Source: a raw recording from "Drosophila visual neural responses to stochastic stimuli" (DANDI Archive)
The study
The authors alter ion channel expression in single neuron types of the fly motion-detection circuit and ask how the timing of excitatory and inhibitory inputs relates to the speed tuning of motion detection. The direction-selective T4 (light edges) and T5 (dark edges) cells compare signals from neighbouring points in space.

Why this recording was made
It is one of many two-photon recordings of CT1, an inhibitory amacrine cell that provides input to T4, in control and manipulated flies. This living female carries RNAi against the calcium channel cacophony in CT1. One greyscale panel shows GCaMP6f in CT1 (brighter when calcium rises), excited at 930 nm; which part of the optic lobe is in view is not stated. The clip lasts 59.69 s (195 frames, about 0.31 s apart, each averaging 4 raw frames at 13 Hz), which blurs faster changes, and comes from late in the recording. Visual stimuli were used in the session, but what was shown here is not stored. Horizontal stripes or uniform flicker are probably stray stimulus light. Frames appear already motion-corrected, so black margins or jumps can occur; bleaching is uncorrected. Contrast is fixed, scale unknown, and orientation may be rotated or mirrored. The clip was not chosen for its content and may be uneventful.

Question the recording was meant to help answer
How does calcium in CT1 behave over time during visual stimulation when cacophony is targeted in this cell?

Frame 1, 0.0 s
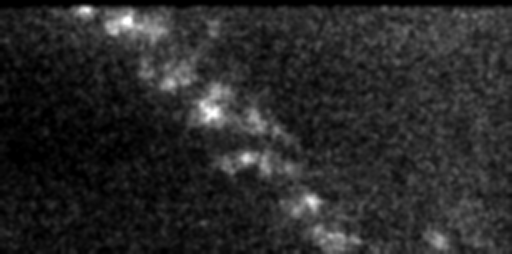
CT1 is a wide-field inhibitory amacrine cell, and the frame catches its neurites as a diagonal chain of GCaMP6f-bright clusters separated by dim gaps. In earlier work, a single CT1 per optic lobe innervates hundreds of columns, in medulla layer M10 and lobula layer 1. Each columnar terminal is joined to the rest by such thin neurite that it behaves almost as an independent unit, responding to light increments in M10 and decrements in the lobula. The clusters are therefore probably terminals of one layer cut in cross-section, though the frame cannot say which layer, or whether each cluster is one column. In M10, CT1 is thought to release GABA onto T4 dendrites, helping shape direction selectivity.

Cacophony is the pore-forming subunit of the fly's Cav2 channel, which admits calcium at presynaptic sites when the membrane depolarises. Knocking it down should weaken or reshape calcium signals, and perhaps inhibition of T4, but how much channel remains here is unknown.

At this moment the terminals differ in brightness, with one mid-chain cluster and those near the upper end strongest. That could reflect local calcium, but also uneven indicator content or depth in the focal plane. Rises and falls over time will separate these.

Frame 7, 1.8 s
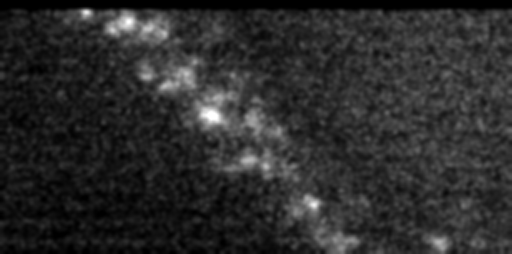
CT1's terminals hold roughly steady calcium over these 1.8 s. No cluster shows a rise or fall that stands out from the frame-to-frame flicker, and the chain does not brighten or dim together. The mid-chain cluster stays the strongest throughout, and its small changes in outline are within photon noise and slight tissue movement.

Because this ranking persists, the differences between terminals look more like uneven indicator content, focal depth or standing calcium levels than brief responses caught in passing. GCaMP6f typically decays over a few hundred milliseconds, so a large, lasting calcium rise should have shown even in these averaged frames, whereas a small or very brief one could be lost.

The quiet could mean that these columns saw no effective contrast change, or that calcium entry is weakened by the cacophony knockdown. Without the stimulus record or a control terminal, this interval cannot separate the two.

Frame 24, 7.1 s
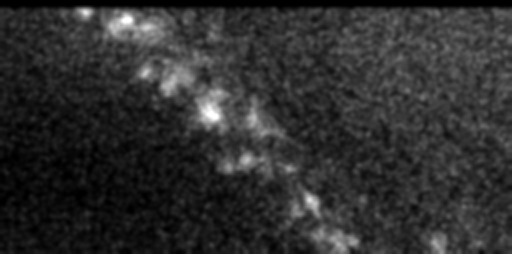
CT1's terminals again hold their calcium near a steady level, now over a further five seconds. The mid-chain terminal looks about 5% weaker around 4-5 s and partly recovers by about 6 s, but the change is close to frame-to-frame flicker and most neighbours do not follow, so I would not call it a response.

Fine horizontal striping crosses the tissue from about 1.8 to 6.8 s and then stops. If it is display light, the visual stimulus changed twice in this interval, and the terminals show no large averaged change at either moment.

Fine neurite comes in and out of view between the lower terminals, most clearly at 2.8 s and faintly now. Because the terminals it joins do not brighten with it, slight movement of the brain through the focal plane is a likelier cause than calcium spreading along the neurite.

Steady fluorescence does not mean CT1 is inactive: it could be releasing GABA tonically, or following fast contrast changes that frame averaging smooths away. Weakened calcium entry after cacophony knockdown also remains possible, but nothing here tests it.

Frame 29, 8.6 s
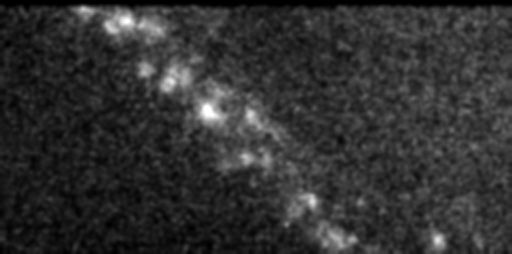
CT1's terminals show no calcium event over these 1.5 s. The mid-chain terminal stays the strongest, and although its bright core becomes more compact by 8.3-8.6 s, its dimmer surround and the neighbouring terminals do not rise with it. Small shifts of the tissue and photon noise explain this more simply than calcium entering one part of the terminal.

The isolated cluster beside the lower end of the chain also sharpens slightly, but no more than it flickers from frame to frame. It could be a CT1 branch outside the main row, though its connection is not visible.

With the striping gone, the dark tissue beside the chain flickers strongly, brightening by about half between 8.3 and 8.6 s. Tissue with almost no indicator cannot do this through calcium, so the display has probably switched to slower changes of light rather than turned off. The terminals do not visibly follow. The baseline now runs to nearly nine seconds, without showing whether the knockdown, the stimulus or frame averaging keeps it flat.

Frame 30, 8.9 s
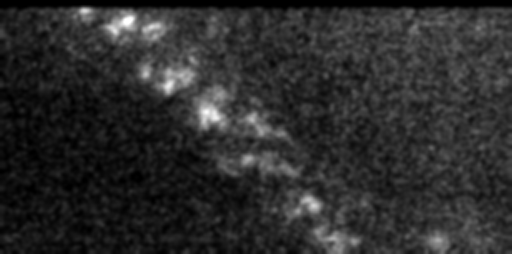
CT1's arbor has probably moved slightly relative to the focal plane, with no clear calcium response in this single 0.3 s step. The bright core of the mid-chain terminal softens and spreads, so the terminal near the upper end now matches it, while the isolated cluster beside the lower end dims. Over the same step, thin processes trailing from two terminals just below mid-chain become easier to follow, and several terminals sit slightly displaced in the same direction.

Gains in some processes, losses in others and a shared displacement fit a small tilt or depth change better than calcium entering CT1 as a whole. Because CT1's columns can act almost independently, opposite local calcium changes remain possible, but one noisy frame cannot establish them. The tissue beside the chain also darkens, probably because stray light fell, which makes the fine neurite stand out more without any calcium rise inside it.

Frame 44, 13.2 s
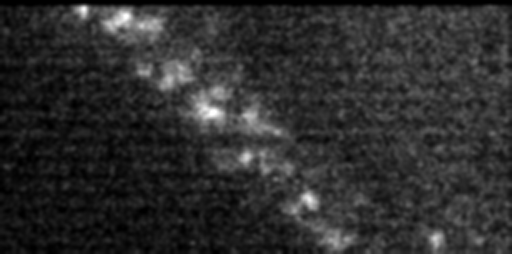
CT1's terminals keep their standing pattern of calcium signal for another four seconds, with no lasting rise or fall shared along the chain. The mid-chain terminal regains its compact bright core by about 10.5 s. Its softening at 8.9 s was therefore a passing fluctuation, consistent with slight movement or noise, though a weak calcium change confined to this column cannot be excluded.

Horizontal striping returns at about 12.2 s, crossing both CT1 and the dark tissue, so the display has probably changed again. Around 12.6 s most terminals brighten briefly, by about 5% on average and about 9% in the mid-chain terminal, even after the stray light measured in the dark tissue is allowed for. That would suit CT1, whose step responses in other work peak and then decay toward baseline (PMC7069908). However, a similar shared brightening at 11.1 s came before the striping, so one occurrence does not establish a response.

By 13.2 s the signal is back near its standing level. If CT1 is following the display here, the averaged change is small, which could mean a weak stimulus, modulation too fast to resolve, or reduced calcium entry after cacophony knockdown.

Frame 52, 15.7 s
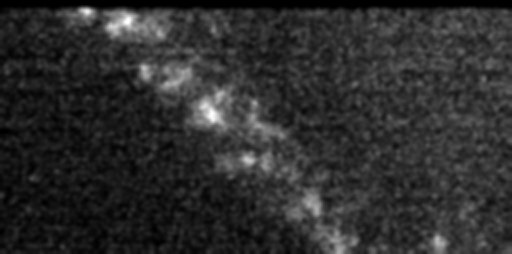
CT1's terminals dim together for about a second and a half, the first shared change in the recording. From about 13.8 to 15.4 s the signal is roughly 6% lower in the mid-chain terminal (8% in its core), 9% in a lower terminal and 4-5% in several others, compared with the seconds around it. The terminal near the upper end changes by only about 2% and the isolated cluster hardly at all. The signal is back near its standing level by 15.7 s.

Stray light does not explain this, because the tissue beside the chain does not dim and the loss remains after background light is subtracted. Sideways movement would brighten one edge of a terminal while dimming the other, and no such pairing appears. A small fall in standing calcium is therefore possible: in the lobula, CT1 terminals lower their calcium when light increases at their own point in space (PMC8371135). A slight change of depth could also dim several terminals at once. Because CT1's columns act almost independently, a calcium fall shared by so many would need a stimulus that reached them all.

Thin neurite joining two lower terminals shows at 14.5 s while they are weak, which fits a small depth change. Striping runs through the whole interval, so the dip begins well after the display changed and is not clearly tied to it. It cannot be credited to the cacophony knockdown.

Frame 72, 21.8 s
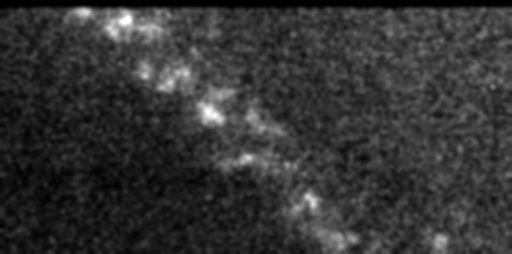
CT1's terminals keep the same standing calcium pattern for six more seconds, with no rise or fall shared along the chain. The mid-chain terminal holds its bright core throughout, so the softenings at 8.9 and 14.2 s did not begin a decline, and there is no obvious loss of signal from bleaching or falling calcium.

The closest thing to a local signal comes at 17.8 s, when one lower terminal shows a compact bright spot that is weaker by 18.8 s. A brief calcium rise confined to one column would fit CT1's compartmentalised arbor, but so would a varicosity passing through focus, and a single appearance cannot decide. The terminal just above mid-chain changes its outline repeatedly without sustained brightening, which favours slight movement or noise.

Striping is strong at 16.6 s and largely gone from 17.8 s. If it is display light, its fading brought no lasting change in CT1's averaged calcium.

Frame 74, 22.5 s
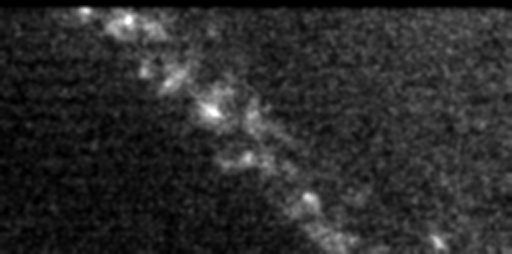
CT1's terminals show no shared calcium rise or fall over these 0.7 s, and the mid-chain terminal stays the strongest. The clearest local change is in the next terminal toward the upper end: it goes from two lobes, to a compact bright spot at its edge at 22.2 s, to a slanted streak at 22.5 s. A faint process now seems to run from it toward the mid-chain terminal, possibly the thin neurite that links columns. Its signal is rearranged more than increased, so a slightly different slice through the same branches is likelier than calcium entering one varicosity.

The isolated cluster and one lower terminal also become more compact, again without lasting growth in signal. Meanwhile the tissue around CT1 darkens and faint striping returns, which suggests that stray light changed. If that marks a change in the display, CT1 gives no evident averaged response within these 0.7 s, though a slower or very brief one could be missed.

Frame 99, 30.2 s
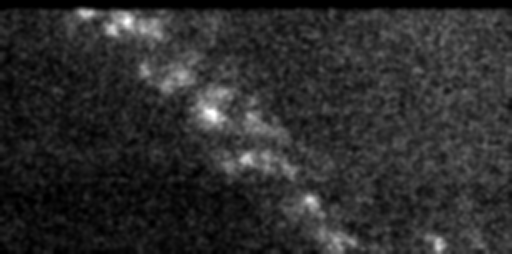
CT1's terminals hold their standing calcium for most of this interval, then dim in part of the chain for just over a second. From about 28.3 to 29.6 s the mid-chain terminal is about 9% weaker and the lowest terminals about 10%, falling some 20% below their mean at 29.2 s, with a smaller loss in the terminal between the arch and the lower end. The terminal just above mid-chain and the isolated cluster do not take part. The mid-chain terminal has recovered by 29.8 s, while the lowest are still slightly weak at 30.2 s.

A dark band crosses the neighbouring tissue at 28.9 s, so less stray light reached that frame. But the band lasts one frame, the terminals stay dim over several, and the loss remains once background light is subtracted. A small fall in calcium in some columns is therefore possible, as at 13.8-15.4 s. The terminals involved are not all neighbours and the upper end changes outline slightly at the same time, so a small tilt or depth change is an equally good account.

Striping runs from 22.3 to about 27 s, so this dip comes after it stops. Dim signal persists in the gap where a process was suggested at 22.5 s, which could be linking neurite or blur from the terminals on either side. At 30 s there is still no bleaching large enough to notice.

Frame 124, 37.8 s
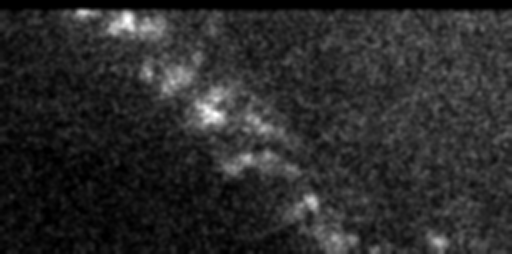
CT1's terminals hold their standing calcium pattern for another 7.6 s, apart from a brief shared dip near the end. At 35.7 s nearly every terminal in the chain is 4-10% below its mean, directly after slightly high values at 35.1 s, and most are back within about a second. The isolated cluster changes least. Background light is already allowed for, so this could be a short fall in calcium or a passing change of depth, and at its deepest it is a single frame.

Striping fills 32.3 to about 37 s. At its start the mid-chain terminal and its lower neighbour each brighten by 3-4% for about a second and a half. That is close to the noise, and the dip comes too late to look like the same response.

The arch-shaped terminal below mid-chain changes form most: its signal breaks into separate lobes at 33.8 s, gathers around a compact spot at 35.4 s, and forms a continuous arch by 37.8 s. Slightly different slices through fine branches, plus noise, explain this better than calcium spreading along the arbor.

A faint thread now leaves a lower terminal, away from the chain. It may be a CT1 neurite entering focus, but one frame cannot establish that. None of this isolates an effect of the cacophony knockdown.

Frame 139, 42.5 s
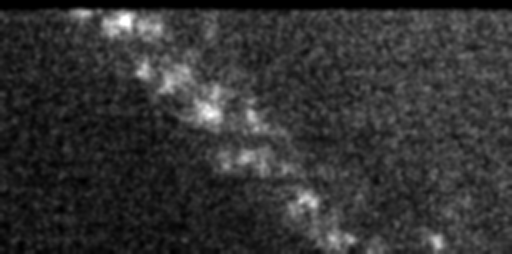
CT1's terminals keep their standing calcium pattern for another 4.7 s, with no shared or sustained rise or fall. The mid-chain terminal and the one near the upper end remain strongest.

The arch-shaped terminal below mid-chain again carries the most visible change. Its arms fade unevenly while a compact spot stands out from about 39.4 to 40.9 s, then the signal is spread more evenly by 42.5 s. A similar spot appeared in this terminal at 35.4 s, so it may be a fixed varicosity, rich in indicator or calcium, that shifts in and out of best focus. A small calcium rise confined to it is possible, but the spot gains little while the rest of the terminal does not follow. The next terminal down alternates between a compact core and a hooked outline, also without lasting gain.

The thread seen at 37.8 s does not persist, so it is poor evidence for a neurite. Faint striping at 42.5 s accompanies no clear averaged response, leaving any effect of the cacophony knockdown untested.

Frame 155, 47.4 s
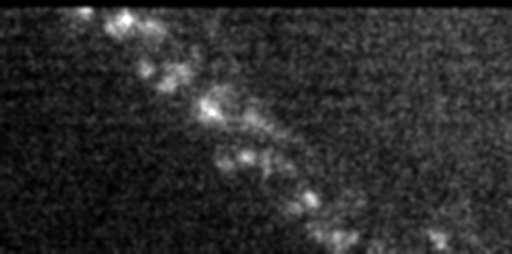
CT1's terminals keep their standing calcium pattern for another 4.9 s, with at most a slight rise. The terminal near the upper end is about 4% above its mean through the interval and the chain as a whole about 2%, which is within the drift seen earlier. The mid-chain terminal has a compact core at 43.4 s that varies only modestly afterward.

The arch-shaped terminal's compact spot is distinct from 44.9 to 46.5 s and softer by 47.4 s. It is the brightest part of this terminal in nearly every frame so far, which strengthens the idea of a fixed varicosity rich in indicator or resting calcium. It outlasts a single brief GCaMP6f transient, so a calcium explanation would need repeated or sustained entry confined to this varicosity; small focal shifts and noise remain simpler.

Dim signal bridges the mid-chain terminal and its lower neighbour at 47.4 s. The same bridge is present at similar strength in the earlier recording once frames are averaged, so it may be a linking neurite, although blur between two bright terminals could add to it.

Striping fills nearly the whole interval, from 42.5 to about 47 s. The small rise overlaps it, but earlier striped periods brought no comparable sustained rise, so it is not evidence of a response and leaves any effect of the cacophony knockdown unresolved.

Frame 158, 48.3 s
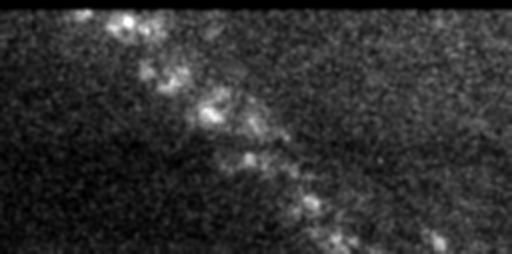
CT1's terminals show no shared or sustained calcium change over these 0.9 s, and the mid-chain terminal and the one near the upper end stay strongest. The mid-chain core only changes outline, while the terminal above it splits into separate lobes at 48.0 s and rejoins by 48.3 s. That is too disordered to suggest calcium entering one column.

The arch-shaped terminal's arms look fainter by 48.3 s, although its compact spot persists. A dark band crosses the tissue on both sides at this level, while tissue nearer the upper end brightens. Once that uneven stray light is allowed for, the arms are about as strong as at 47.4 s, so no local fall in calcium is needed. The striping has just ended, and such frame-wide swings in light are typical of the periods without it, so the display is probably still changing, only more slowly.

The dim bridge between the mid-chain terminal and its lower neighbour holds its strength to 48.0 s and weakens at 48.3 s as the dark band appears. It is therefore a lasting structure, possibly linking neurite.

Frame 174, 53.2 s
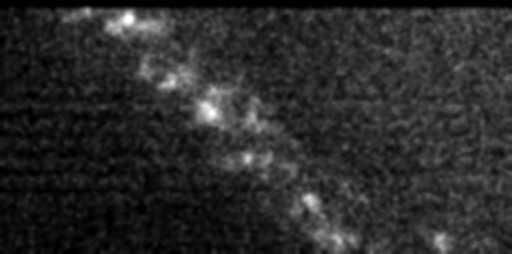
CT1's terminals keep their standing calcium pattern for another 4.9 s, with no shared or sustained rise or fall. The mid-chain terminal's core spreads at 50.8 s and is compact again by 51.7 s, much like its earlier softenings, while the terminal near the upper end holds steady. A dip confined to one column is possible, but a small focal shift or noise is enough to explain it.

The arms of the arch-shaped terminal are stronger again at 49.2 s, which fits the view that uneven stray light exaggerated their fading at 48.3 s. They vary afterward, while the compact spot keeps returning to the same place, as expected of a fixed varicosity with more indicator or higher resting calcium.

Clear striping returns at 53.2 s, mainly across the tissue beside the chain. If it is display light, CT1 shows no obvious averaged response in that frame, though a delayed one could still follow. The effect of the cacophony knockdown remains untested.

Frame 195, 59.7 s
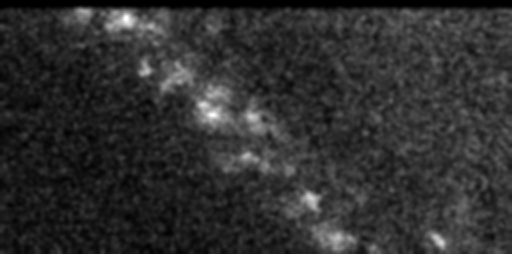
CT1's signal declines slowly in the upper part of the chain over these last 6.5 s. By the final second and a half the terminal near the upper end and its neighbours toward mid-chain are about 8-10% weaker than at 50-54 s, and the arch-shaped terminal's spot by a similar amount. The mid-chain terminal loses only about 2%, and the isolated cluster and surrounding tissue hardly change.

Bleaching should affect all terminals from the start, so it does not explain a late fall in some of them. A slow tilt or depth change would suit the uneven pattern. Falling calcium in some columns would too, and this recording cannot separate the two.

The striping continues to about 57.5 s and is gone by 58 s. The decline begins during it and continues after it, so neither the start nor the end of the striping brings a clear response. The mid-chain terminal changes form rather than strength: its core is slanted at 55.4 s, branched at 58.5 s and split into two unequal spots at 59.7 s. Its upper neighbour draws into a slanted streak at 57.5 s, much as at 22.5 s, so this may be a fixed branch returning to focus.

Across the minute, the lasting brightness ranking points to differences in indicator content, depth or resting calcium. Tonic GABA release or fast, averaged-out signalling remains possible, and without the stimulus record and a matched control, the nearly flat calcium cannot be credited to the cacophony knockdown.

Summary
CT1 is a wide-field inhibitory amacrine cell. In other work, its columnar terminals act as nearly independent units, responding to light increments in the medulla and decrements in the lobula (PMC7069908), and its M10 terminals are thought to inhibit T4. Cacophony, a Cav2 channel, should admit calcium when a terminal depolarises.

Here a diagonal chain of GCaMP6f-bright clusters, probably terminals of one layer, keeps a nearly steady signal from 0 to 59.7 s, with no large transient. The mid-chain terminal and the one near the upper end stay among the strongest. Small changes remain after stray light is subtracted: several terminals dim by 4-9% at 13.8-15.4 s, the mid-chain and lowest by about 10% at 28.3-29.6 s, most briefly at 35.7 s, and the upper part of the chain by 8-10% over the last five seconds. These could be falls in standing calcium or small depth changes. There is no obvious bleaching.

The striping is regular: about 5 s on and 5 s off, starting near 2, 12, 22, 32, 42.5 and 53 s. The periods between carry stronger frame-to-frame flicker, so the display probably alternated between two kinds of stimulus.

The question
The movie answers this partly. In this knockdown fly, averaged calcium hardly differs between striped and unstriped periods (0.6 ± 0.5%, six cycles). The mid-chain terminal and its lower neighbour brighten by about 2-3% for roughly 1.5 s at all six onsets, slightly more than the tissue alongside. This hints at a weak onset response, but it is tiny and was picked out from several terminals. The shared dips do not recur in each cycle.

Flatness is not shown to be the effect of losing cacophony. Another knockdown fly with the same stripe timing shows repeated dips of about 20-35% lasting seconds, and a control fly with that timing (possibly imaged in the lobula) also shows slow changes of that size. Some of these may be movement in depth. Knockdown strength, layer, responsiveness of the imaged columns and averaging could all differ. Settling it needs the stimulus record, unaveraged frames, measured knockdown and matched controls.

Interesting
1. The dips at 13.8-15.4 and 28.3-29.6 s involve several terminals, while the tissue beside them hardly dims. A fall in tonic calcium would briefly relax CT1's inhibition of its targets, but a depth change could mimic it. I am confident that the signal falls, not of the cause. A co-expressed calcium-insensitive red marker would separate these.

2. The arch-shaped terminal below mid-chain has a compact spot that is its brightest part in nearly every frame from 0.0 to 59.7 s. It may be a varicosity, perhaps a release site or local calcium store. Its fixed position is well supported; its identity is a guess. Z-stacks with tagged Bruchpilot and an ER marker would test this.

3. An isolated cluster beside the lower end persists, as do a faint spot between it and the chain and a dim bridge from the mid-chain terminal to its lower neighbour. These could be CT1 branches or the thin neurite that links columns, though blur may add to the bridge. Persistence is well supported, identity is not. Tracing the cell through a volume, with a single-cell label, would show whether they connect.

